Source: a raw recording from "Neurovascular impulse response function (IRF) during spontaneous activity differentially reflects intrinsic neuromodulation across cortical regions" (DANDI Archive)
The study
The authors image the dorsal cortex of awake, head-fixed mice through a wide-field microscope and ask whether the coupling between neuronal activity and blood vessels depends on neuromodulation and arousal, and how it differs across cortical regions.

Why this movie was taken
It is one of many spontaneous-activity runs, with no stimulus, and was not chosen for what it shows. Female Thy1-jRGECO1a mouse, about 129 days old, with a GRAB norepinephrine sensor. One of two imaged hemispheres, front up, midline at left; the picture may be rotated or mirrored. Four simultaneous panels, brighter meaning more, left to right: neuronal calcium (-6.6 to +6.5% dF/F); norepinephrine (-6.2 to +4.0% dF/F); total hemoglobin change, i.e. blood volume (-1.3 to +3.2 uM); deoxyhemoglobin change (-3.5 to +3.7 uM). Processed change-from-baseline frames 3197-3572 of 6000, 10 Hz, averaged in pairs: 0.2 s per frame, 37.4 s. Smoothed; masked outside brain; single cells not resolved; scale not recorded. Vessel outlines or dimming in panels 1-2 can be artefacts. The listed pupil (0.30) and whisking (0.13) values stay at the run medians throughout, so may be uninformative.

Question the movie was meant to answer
How do spontaneous calcium, norepinephrine and hemoglobin signals vary over time and across the cortex, and how are they related?

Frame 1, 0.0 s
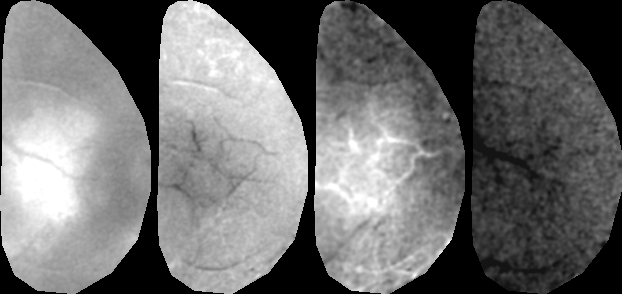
This is the dorsal cortex of one hemisphere in an awake mouse. Excitatory neurons, mostly pyramidal cells, carry jRGECO1a, so their calcium reports pooled local spiking and synaptic drive. The GRAB sensor reports norepinephrine, which locus coeruleus axons release broadly with arousal. Active neurons, with interneurons and astrocytes, normally relax arteriolar smooth muscle within about a second. Blood volume then rises, and the extra oxygenated inflow washes out deoxyhemoglobin; norepinephrine can itself constrict arterioles. With no stimulus, the recording asks how these signals covary across regions.

The cortex is already in an active, hyperemic state. Neurons in a large medial patch midway along the hemisphere, probably medial sensorimotor and parietal cortex, have calcium well above baseline, while frontal and lateral cortex sits near it. Total hemoglobin is raised over much the same territory and strongest along branching surface vessels, probably dilated pial arteries. Deoxyhemoglobin is below baseline nearly everywhere, lowest in a large vessel running to the midline, probably a vein draining oxygen-rich blood, so supply exceeds consumption. Norepinephrine appears moderately high frontally and laterally; its dip over the engorged patch, with vessel-shaped shadows, may be residual hemoglobin absorption. One frame cannot show which signal led.

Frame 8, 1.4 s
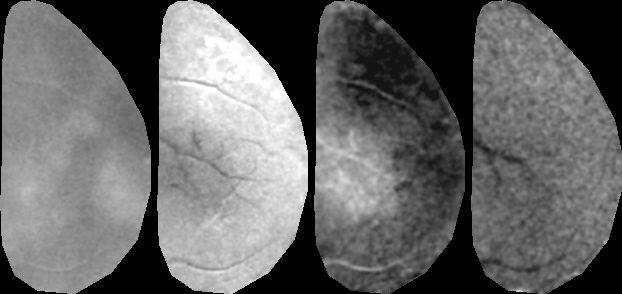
The active patch is switching off, and the blood supply follows with a delay. Medial pyramidal neurons lose most of their raised calcium within about a second, while blood volume there peaks around 0.2-0.4 s and then declines. This order fits neurovascular coupling, in which dilation outlasts the activity that drove it.

The branching surface vessels fade faster than the tissue patch beneath, probably because pial arteries are re-constricting while capillaries and veins empty slowly. Deoxyhemoglobin climbs from its low near 0.4 s back toward baseline as inflow drops, but the large vein stays low, probably still carrying earlier oxygen-rich blood.

Frontal and lateral cortex drops to or below baseline blood volume as the norepinephrine signal rises there. Norepinephrine-driven constriction could explain this, but less hemoglobin absorption would also brighten the sensor. By 1.4 s a modest new calcium patch appears in posterolateral cortex, where blood volume has not yet risen.

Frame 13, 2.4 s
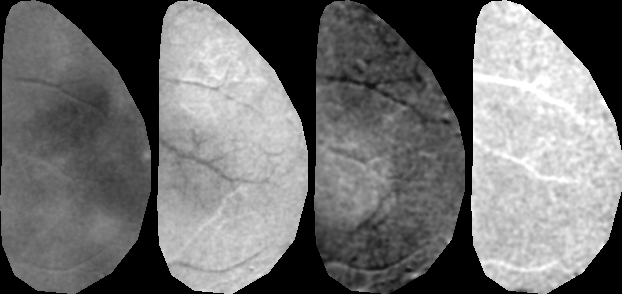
The cortex has moved from oversupply to net deoxygenation. Deoxyhemoglobin rises from slightly below baseline to about 2.4 µM above it across the whole hemisphere. Medial blood volume falls until about 1.8–2.0 s and then levels off, so less arterial blood is arriving while tissue keeps extracting oxygen. In the large mid-hemisphere vein, the lateral tributary turns deoxygenated by 1.8 s and the trunk near the midline follows by 2.2 s, probably because darker blood is displacing oxygen-rich blood as it drains medially. The frontal surface vessel also becomes strongly deoxygenated, so it is probably a vein.

Meanwhile, lateral neurons, probably in sensory cortex, fire a brief burst at 1.8–2.0 s with a small focus anteromedial to it. Calcium then falls below baseline, most deeply around that focus, perhaps a synchronized quiet phase.

Norepinephrine reaches a hemisphere-wide peak at 1.8–2.0 s, about 2% above baseline on average, just as blood volume is lowest, and then falls by half by 2.4 s. The rise includes medial cortex. Lower hemoglobin absorption should brighten the sensor here, but rising deoxyhemoglobin works against that, so part of the peak is probably real release, as a pulse of arousal would give.

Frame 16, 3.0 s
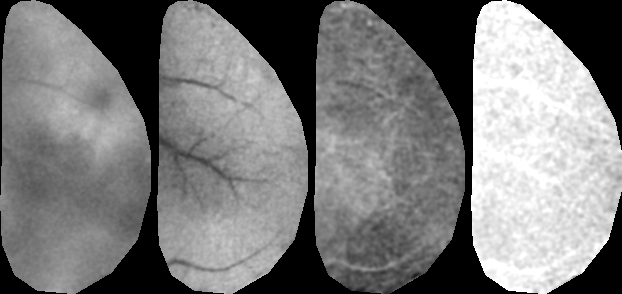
Deoxygenation deepens across the whole hemisphere while blood volume stops falling. Deoxyhemoglobin climbs until tissue nearly matches the veins near the display's upper limit, yet total hemoglobin recovers frontally and laterally to slightly above baseline, mostly by 2.6–2.8 s, and the medial patch stays modestly raised. The two changes nearly cancel, so oxygenated hemoglobin is not falling further but stays at its low, about 2 µM below baseline. The blood refilling the cortex is therefore mostly dark, probably because slowed blood has given up its oxygen and lingers in capillaries and veins.

Norepinephrine falls from above baseline to slightly below it, dropping most between 2.2 and 2.8 s. Returning volume darkens the sensor, and the deepening vein shadows show that. But the fall is just as large over medial cortex, where volume barely changes, so the norepinephrine pulse itself is probably ending.

Neurons are leaving their quiet phase piecemeal. Frontal and lateral patches flash at 2.6 s, low calcium shrinks to two main foci by 2.8 s, then a frontolateral band rises above baseline at 3.0 s, sparing the anterolateral focus. This burst is too recent to explain the blood-volume recovery. The lateral burst at 1.8–2.0 s could contribute laterally, but not to a recovery this widespread.

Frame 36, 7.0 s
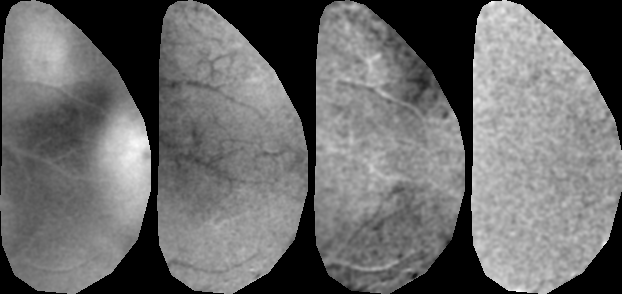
The hemisphere is reoxygenating while arterial tone shifts region by region. Deoxyhemoglobin drops sharply between 3.4 and 4.4 s to about 0.5 µM above baseline, then creeps up to about 1 µM; so uniform a fall suggests a global change in flow or blood oxygenation. Yet branching anterolateral and posterior vessels narrow from about 3.8 s and are darkest at 4.4–4.8 s while the large veins stay raised, so these are probably pial arteries constricting. This comes about 2.5 s after the norepinephrine peak at 1.8–2.0 s; norepinephrine is now slightly below baseline, so a delayed adrenergic constriction is possible but unproven. Anterolateral branches refill by 5.6–5.8 s, though their territory empties again by 6.4–7.0 s; posterior ones recover only partly by 7.0 s.

Neurons alternate between regions. A central-anterior burst from 4.2 s rings the quiet anterolateral focus at 5.0 s. Lateral cortex, probably sensory, ignites at 5.2–5.4 s, fades briefly, then fires hard at 6.0–6.4 s with a frontal, possibly motor, patch. The cortex between them falls silent. Lateral blood volume climbs from below baseline to above it, starting at 5.2 s and continuing through 7.0 s, consistent with coupling, but posterior arteries relax without comparable firing.

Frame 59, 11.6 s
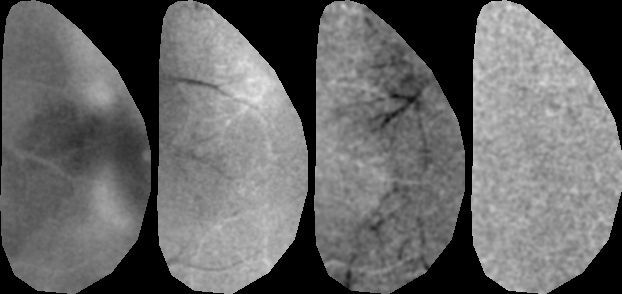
Lateral and frontal neurons peak and the vascular response arrives behind them. Their firing strengthens again to a maximum at 7.4 s and collapses by 7.8 s. Blood volume at both sites climbs from before 7.0 s to a plateau at 7.6–8.6 s, filling a forked frontal vessel, probably a pial artery, and fades slowly after 9 s. Against the first strong firing at 6.0–6.4 s, this place-matched lag of just over a second is clear neurovascular coupling. The frontal vein and lateral tissue lose a little deoxyhemoglobin at 7.4–8.6 s, as extra inflow would cause, before it rises again by 10.0 s.

Neurons then recruit a diagonal central-to-lateral band at 10.0 s, but it falls silent by 10.8 s. An anterolateral focus and then a posterolateral one fire from about 11.0 s, the first peaking at 11.4 s.

The anterolateral arterial tree narrows at about 8.0 s beside the engorged frontal and lateral cortex, reopens by 9.6 s, and constricts more sharply from 10.8 s, reaching its low at 11.4 s. With the trough at 4.4 s, these come 3.4–3.6 s apart, like slow vasomotion; that cortex was also quiet from 8.2 to 10.6 s. Norepinephrine brightens there from 10.4 s, but its bright vessel outlines mark reduced hemoglobin absorption. Posterior branches darken again from 7.8 s.

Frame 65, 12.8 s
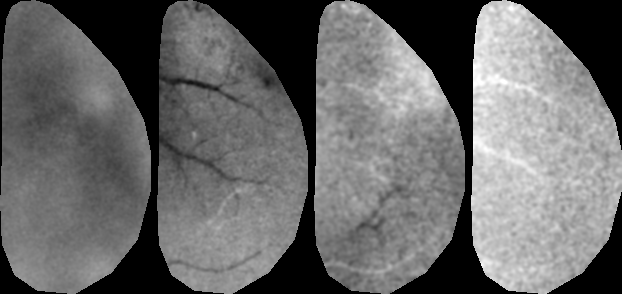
The anterolateral arterial tree relaxes and its territory fills, following the burst beneath it. Those neurons have been firing since 11.0 s, peaked at 11.4 s, fired again at 12.0 s and fall below baseline by 12.4 s. The dark branches dissolve by about 12.2 s, and blood volume climbs from its trough at 11.2–11.4 s to well above baseline by 12.8 s. The rise begins within a second of the first firing and is still building about 1.4 s after its peak, which fits neurovascular coupling. The silent lateral cortex stays relatively low in volume, and posterior branches reopen only partly.

Norepinephrine rises briefly to 12.4 s and then falls about 2% across the hemisphere by 12.8 s. Its darkest spot lies within the engorged territory and its vein shadows deepen, so hemoglobin absorption shapes that local pattern. But the fall is as strong over medial cortex, where volume rises little, so some of it is probably norepinephrine itself.

Deoxyhemoglobin rises nearly everywhere and peaks at 12.4 s, even over silent cortex. Blood volume across the hemisphere bottomed at 12.0–12.2 s, so the drop in arterial inflow is a likelier cause than local consumption. By 12.8 s it eases laterally while the veins stay dark-blooded. A broad posteromedial burst at 12.4 s fades by 12.8 s.

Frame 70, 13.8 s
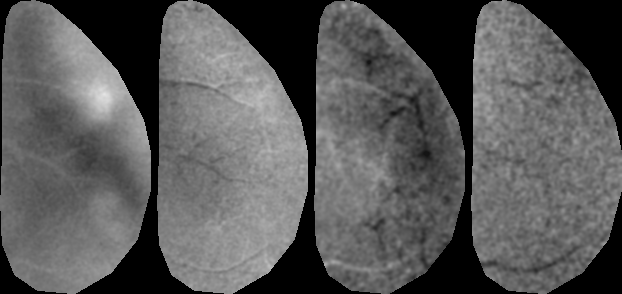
The anterolateral arterial tree has gone from dilation back to constriction. Its territory is fullest around 13.0 s, empties from 13.4 s, and by 13.8 s its branches stand out sharply below baseline. Neurons there are firing strongly from 13.6 s, beside a silent diagonal band; the vessels were already narrowing, so this burst did not start the constriction. The same tree was narrowest at 11.4 s, and at 8.0 and 4.4 s before that, so local tone is cycling every three seconds or so.

Central and posteromedial cortex is fullest at 13.0–13.4 s, about a second after the 12.4 s burst, which coupling could explain. But the whole hemisphere refilled over the same second, so a shared swing in flow contributes.

Deoxyhemoglobin drops abruptly by 13.0 s, first anterolaterally where inflow was greatest, and by 13.6 s it has fallen about 3 µM almost everywhere, to below baseline. The frontal vein turns relatively oxygen-rich by 13.6–13.8 s as that blood probably drains.

Norepinephrine rises again from its low at 13.2–13.4 s, reaching baseline anterolaterally by 13.8 s but staying about 1% below it on average. Renewed adrenergic tone fits, and bright vessel outlines show that crosstalk adds to it.

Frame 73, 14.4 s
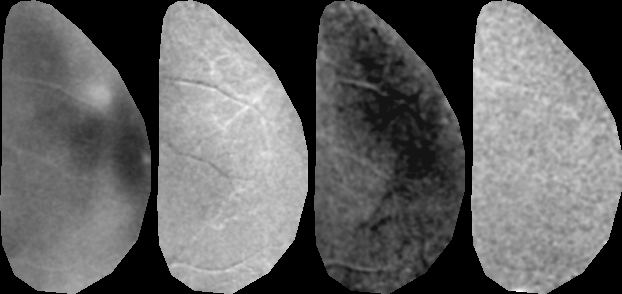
The anterolateral constriction deepens and spreads from the arterial tree into the tissue it supplies. The branches darken first, at 14.0 s. By 14.4 s the surrounding frontal-to-lateral cortex reaches the bottom of the blood-volume display, probably because downstream microvessels receive less blood. Medial cortex falls only to about baseline, and the large frontal vein stays engorged, so the arterial side is losing volume.

Deoxyhemoglobin rises above baseline across the hemisphere, and the veins' oxygen-rich outlines vanish by 14.2 s. With total hemoglobin falling, oxygenated hemoglobin must be dropping, as reduced inflow predicts.

The anterolateral neurons that were firing from 13.6 s are fading but remain above baseline, so constriction here opposes local activity. The silent band breaks into central and lateral foci, and lateral quiet could reinforce the constriction there.

Norepinephrine climbs about 3% in a second, nearly equally over every region, and is above baseline almost everywhere by 14.4 s. The tree's bright outline shows that reduced hemoglobin absorption inflates the signal, but volume losses of 1–2 µM should account for less than half of the rise. A second pulse of release is therefore likely, and it could deepen the constriction. It need not have started it, because the arteries were already narrowing by 13.6 s, before most of the rise.

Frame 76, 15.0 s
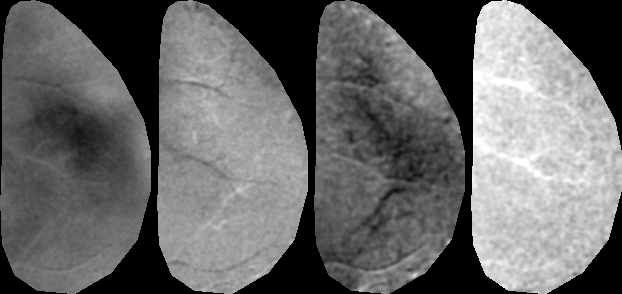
The anterolateral constriction ends, and its oxygen cost becomes visible. Blood volume there reaches its minimum at 14.6 s, then recovers to baseline or above by 15.0 s. Neurons in that territory, which I had described as fading, strengthen again at 14.6–14.8 s before going quiet by 15.0 s. Refilling about 1.2 s after firing began at 13.6 s fits delayed neurovascular coupling, so the constriction need not have overridden it. Central-lateral cortex, beside a deepening silent focus, stays low in volume, and the posterior branches remain constricted.

Deoxyhemoglobin surges across the hemisphere, with the frontal vein turning dark-blooded at 14.6 s and the mid-hemisphere vein by 14.8 s. Because even silent cortex deoxygenates, earlier low inflow and continued extraction are likelier causes than local firing. This resembles 2.4–3.0 s, when deoxygenation also deepened as volume recovered.

Norepinephrine falls to near baseline, as easing adrenergic tone would predict, but outlines persisting along the constricted posterior branches again indicate hemoglobin crosstalk.

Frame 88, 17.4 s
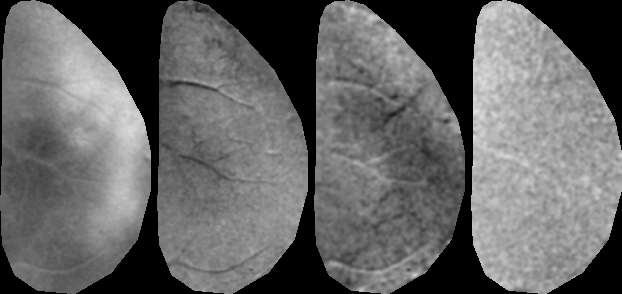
The hemisphere is reoxygenating as its arteries reopen. Deoxyhemoglobin falls from 15.0 to 15.8 s and then eases to about 1 µM above baseline, with the veins losing most of their dark-blooded contrast. The constricted posterior branches relax by 15.6–16.2 s, after only a weak posterior calcium rise at 15.4 s, so eased global tone probably contributes more than local firing.

Anterolateral neurons fire at 16.0 s and then harder from 16.6 to 17.4 s. Blood volume there stays high until about 16.6 s and then drains by two thirds by 17.4 s, just as firing is strongest, and a branch of the arterial tree narrows. This is the next trough of the local tone cycle, about 3.2 s after the last, and again it meets a local burst rather than following quiet.

The silent focus moves from central to lateral cortex by 15.4 s and lasts to 16.2 s, matching low volume there, and central cortex falls quiet again at 16.6–17.2 s. Lateral neurons then ignite as a broad band by 17.4 s, too recently for a vascular response.

Norepinephrine falls further below baseline, as waning adrenergic tone would predict. However, its bright posterior outlines vanish as those branches refill, again implicating hemoglobin crosstalk.

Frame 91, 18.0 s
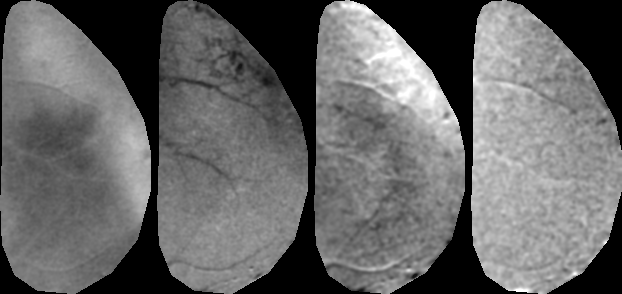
The anterolateral and frontal cortex is now receiving a strong, local surge of blood. Volume there climbs from about 17.6 s and is near the top of the display by 18.0 s, with branches standing out, probably dilating pial arteries. Neurons in this territory fired from 16.6 s and were still active at 17.4 s, so a lag of about a second fits neurovascular coupling. The arterial trough at 17.4 s was shallower than the earlier ones and reverses within half a second, so the local tone cycle may be carrying the surge as well.

By 18.0 s deoxyhemoglobin is falling over the engorged tissue. The frontal vein's lateral segment turns oxygen-rich while its medial trunk remains dark-blooded, as expected if fresh washout is draining toward the midline.

The lateral neuronal band contracts to an intense focus at 17.6–17.8 s, then fades by 18.0 s; blood volume there has risen only slightly. Central cortex falls more deeply quiet and stays low in volume.

Norepinephrine dims mainly over the engorged cortex, in vessel-shaped patches, so hemoglobin absorption is likelier than a local drop in release.

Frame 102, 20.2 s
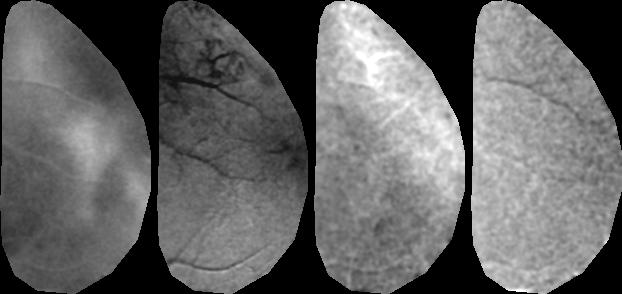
The lateral and frontal cortex goes through another round of firing and blood delivery. Frontal neurons light up at 18.4 s, and lateral neurons, probably sensory, burst at 18.2 and 18.8 s. They fire again, harder and spreading inward, at 19.4–19.6 s and collapse by 19.8 s. A central-lateral patch takes over at 20.0 s and is already fading at 20.2 s, while anterolateral neurons are silent. The earlier anterolateral surge of blood is meanwhile fading. Volume then rises again in the forked frontal vessel at 19.8 s and along the lateral band by 20.2 s. This is roughly a second after the firing at each place and fits neurovascular coupling. Posterior branches are slightly narrowed until about 18.8 s and relax by 19.6 s without comparable local firing; the sharp vessel edges at 19.2 s are partly slight brain movement.

The frontal vein turns oxygen-rich along its length by 18.4 s, supporting the medial drainage I proposed.

Norepinephrine stays below baseline, but its darkening over the engorged lateral cortex and veins probably reflects oxygenated-hemoglobin absorption, so it is weak evidence for falling adrenergic tone.

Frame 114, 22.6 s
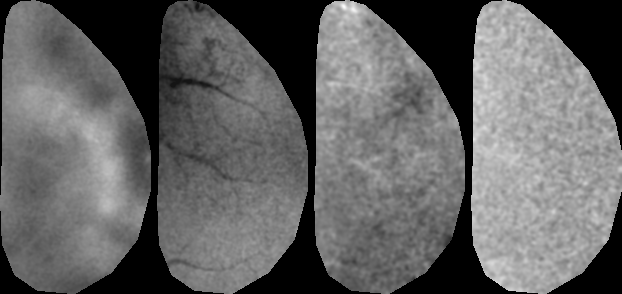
Neurons are now alternating between firing and silence faster than the vessels can follow. Central cortex loses its 20.0 s burst, is deeply silent by 20.6 s, rejoins a broad frontal-central activation at 21.0 s, then falls silent again by 21.8 s, while a narrow lateral band ignites at 21.4 s. This roughly one-second alternation resembles cortical up and down states, though calcium alone cannot establish that. By 22.6 s an arc of active cortex runs from medial-frontal to lateral regions, bordered by quiet anterolateral and far-lateral zones.

The frontal-lateral blood surge persists at 20.6 s, then drains. Central vessels stand out at 21.0–21.4 s, plausibly answering the 20.0 s burst, but no surge follows the 21.0 s activation; intervening silence may cancel its dilating drive. The anterolateral arterial tree, open since 18.0 s, narrows again by 22.6 s beneath cortex that has been mostly quiet. This is about 5 s after its last trough, so its cycle has slowed.

Deoxyhemoglobin rises as inflow wanes, and the frontal vein loses its oxygen-rich contrast by 21.8 s. Norepinephrine recovers laterally toward baseline as volume falls there, and hemoglobin crosstalk remains a sufficient explanation for that local change.

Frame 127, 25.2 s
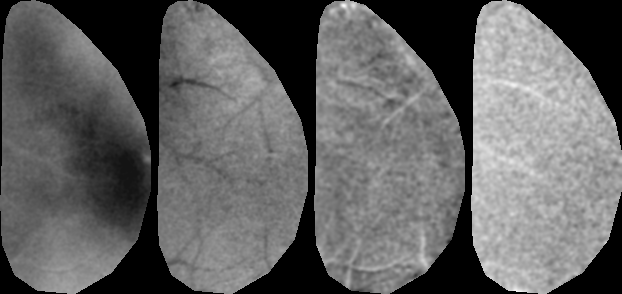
Synchronized silence is moving through the cortex while arterial tone diverges by region. The active arc collapses by 23.0 s, and central neurons fall deeply quiet at 23.4–24.0 s as lateral, posterolateral and posterior cortex fires. Central neurons then rebound at 24.4 s. By 24.6 s silence already covers lateral and central-anterior cortex; it is deepest at the lateral margin by 24.8 s and extends inward by 25.2 s. This resembles local down states giving way to renewed firing, though calcium alone cannot prove it.

The posterior branches that repeatedly constricted now hold extra blood from 24.0 s, and a forked anterolateral branch follows from 24.4 s. These are probably dilating pial arteries. The posterior firing barely precedes its vessels, so conducted dilation or eased global tone may contribute; the anterolateral response could be a late effect of the 22.6 s arc. Frontal branches instead narrow by 25.2 s.

Deoxyhemoglobin rises after 24.0 s and the veins turn dark-blooded, so these dilations have not restored oxygen balance. Norepinephrine edges upward overall, but new arterial shadows show continuing hemoglobin crosstalk.

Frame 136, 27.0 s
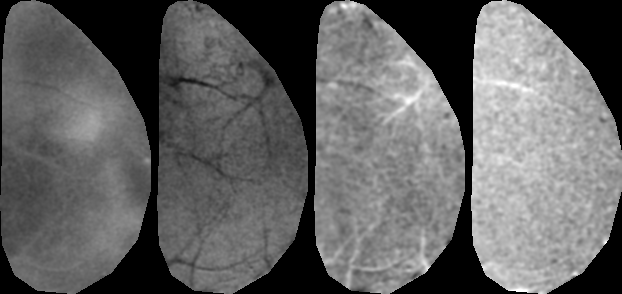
A wave of silence followed by rebound firing crosses lateral and anterior cortex, and the anterolateral arteries engorge further. Lateral neurons go from silence at 25.2 s to an intense burst by 25.6 s, while deep silence now covers anterolateral and central-anterior cortex. Firing then appears posterolaterally at 25.8–26.0 s, anterolaterally at 26.0–26.4 s, and central-anteriorly at 27.0 s. This succession resembles a travelling down-to-up transition, though calcium alone cannot prove it.

The forked anterolateral tree was already wider than its surroundings before the local burst, and it keeps filling through the silence at 25.6 s and stands out strongly by 27.0 s. Local firing at 26.0–26.4 s can explain the later gain, with a lag of about a second, but not the onset, so relaxing tone or conducted dilation probably contributes. The narrowed frontal branches largely recover. Lateral tissue gains nearly 1 µM in the second after its burst, a moderate but place-matched response.

Deoxyhemoglobin stays high and the frontal vein remains dark-blooded, so washout has not yet followed. Norepinephrine falls across the hemisphere, including cortex with little volume change, so adrenergic tone may be waning, although deepening arterial shadows show that hemoglobin absorption contributes.

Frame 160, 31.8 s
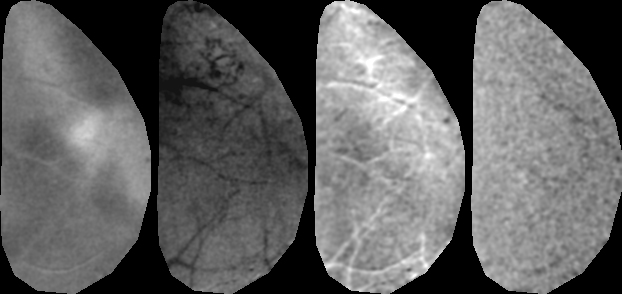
Lateral and anterolateral neurons fire in repeated bursts, and blood answers them unevenly. The anterolateral tree is at its widest at 27.2–27.4 s and then empties to a trough near 28.6–28.8 s. Neurons beneath it burst at 28.4 s and most strongly at 28.8 s, and the territory refills by 29.4–30.2 s, about a second later. Lateral neurons burst intensely at 27.8 s and fall silent by 28.6 s with only a small rise in volume there. They fire again at 29.8–30.2 s, and this time volume more than doubles by 31.0 s. Frontal neurons activate at 30.2 s and join an oblique frontal-to-lateral band at 31.0 s. By 31.8 s that territory is engorged along forked branches, probably dilating pial arteries, while the quieter central patch stays relatively low in volume. Posterior branches also refill after firing at 30.2 s. The lags fit neurovascular coupling, but similar bursts draw different amounts of blood.

Deoxyhemoglobin falls to about baseline by 28.8–29.0 s, and the large veins turn oxygen-rich by 29.4 s, so the washout missing at 27.0 s has arrived and is draining. It rebounds at 30.4 s and falls again with the new inflow by 31.2 s.

Norepinephrine ends well below baseline, so adrenergic tone may be low and permit dilation. However, its darkest areas surround the engorged frontal vein and branches, implicating hemoglobin absorption, and paired light-dark vessel edges at 30.2 s suggest slight brain movement.

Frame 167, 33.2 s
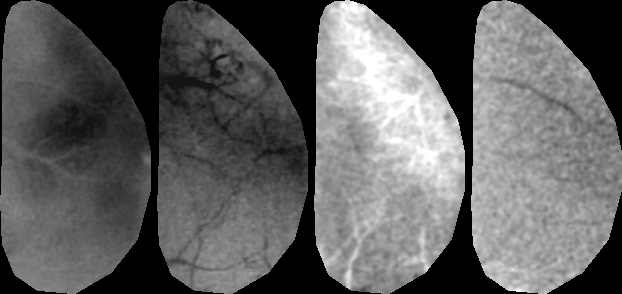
The oblique frontal-to-lateral cortex now receives its blood after the neurons beneath have largely gone quiet. Firing leaves the central-lateral focus after 31.8 s and moves to the lateral margin, peaking there and in a medial-frontal patch at 32.4 s. Between them an abrupt silent band opens, and deep quiet settles centrally and anterolaterally by 33.2 s. This could be an up-to-down transition, unproven by calcium alone.

Blood volume meanwhile climbs until much of the band reaches the display's upper limit at 33.0–33.2 s. This fits coupling to firing one to two seconds earlier, with dilation outlasting it. Posterior tissue loses a little volume by 32.8 s although its arteries stay dilated.

The frontal vein becomes progressively oxygen-rich while tissue deoxyhemoglobin changes little, so the added blood must be mostly oxygenated.

Norepinephrine dims most over the engorged band and vein by 32.8–33.0 s, but brightens posteriorly as volume falls. That mirror image makes hemoglobin absorption likelier than regional release, weakening my suggestion of low adrenergic tone.

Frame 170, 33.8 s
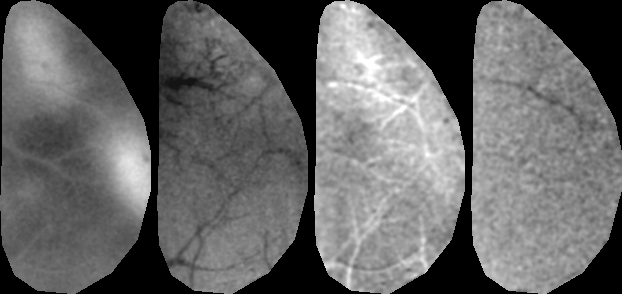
Neurons flanking the silent zone switch back on while the previous blood surge drains away. Silence deepens centrally and reaches into anterolateral cortex at 33.4–33.6 s. Frontal neurons, possibly motor, recover from 33.4 s, and lateral neurons, probably sensory, brighten gradually before igniting intensely by 33.8 s. The silent zone shrinks and becomes shallower as they do. This again resembles a local down-to-up transition, with frontal and lateral sites rising together rather than as one clear wave.

Blood volume falls first in the diffuse frontal-to-lateral tissue, leaving forked branches and the frontal vein standing out by 33.8 s. The capillary bed is probably emptying into that vein, which stays oxygen-rich. The decline fits the quiet at 32.4–33.2 s; the new bursts are too recent to have a vascular response. Posterior volume is steady and the posterior arteries stay dilated.

Norepinephrine evens out as lateral cortex loses its dark shadow with falling volume, further supporting hemoglobin absorption over regional release.

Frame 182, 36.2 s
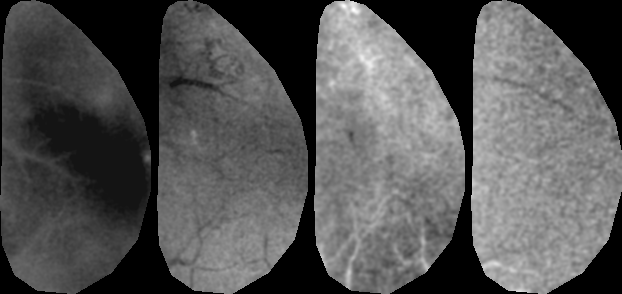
The lateral burst recruits neighbouring cortex, briefly holds up its blood supply and gives way to the deepest silence so far. Lateral firing spreads anteromedially by 34.2 s as the frontal patch strengthens, then collapses by 34.6 s, leaving a narrow band along its inner edge. Activity shifts to a central-lateral focus at 35.0 s, while lateral neurons fall quiet by 35.4 s. After partial recovery, a central-to-lateral swath drops to the display floor by 36.2 s. So abrupt and coherent a loss resembles a synchronized down state, unproven by calcium alone.

Lateral volume, draining since 33.2 s, pauses and gains only about 0.2 µM at 34.4–34.8 s after the bursts, then drains steadily by 35.8 s: coupling is visible but weak against the fall. Posterior tissue loses volume from about 34.2 s to a low at 35.2 s as its neurons go quiet at 34.0–34.6 s, although larger vessels there stay dilated. The anterolateral tree blends back into its surroundings by 35.6 s. The 36.2 s silence is too recent to have a vascular consequence.

The frontal vein loses its oxygen-rich contrast by 34.6 s and regains it by 35.8 s, probably as new washout drains. Norepinephrine dims over the relatively engorged lateral patch and clears with it, again favouring hemoglobin absorption.

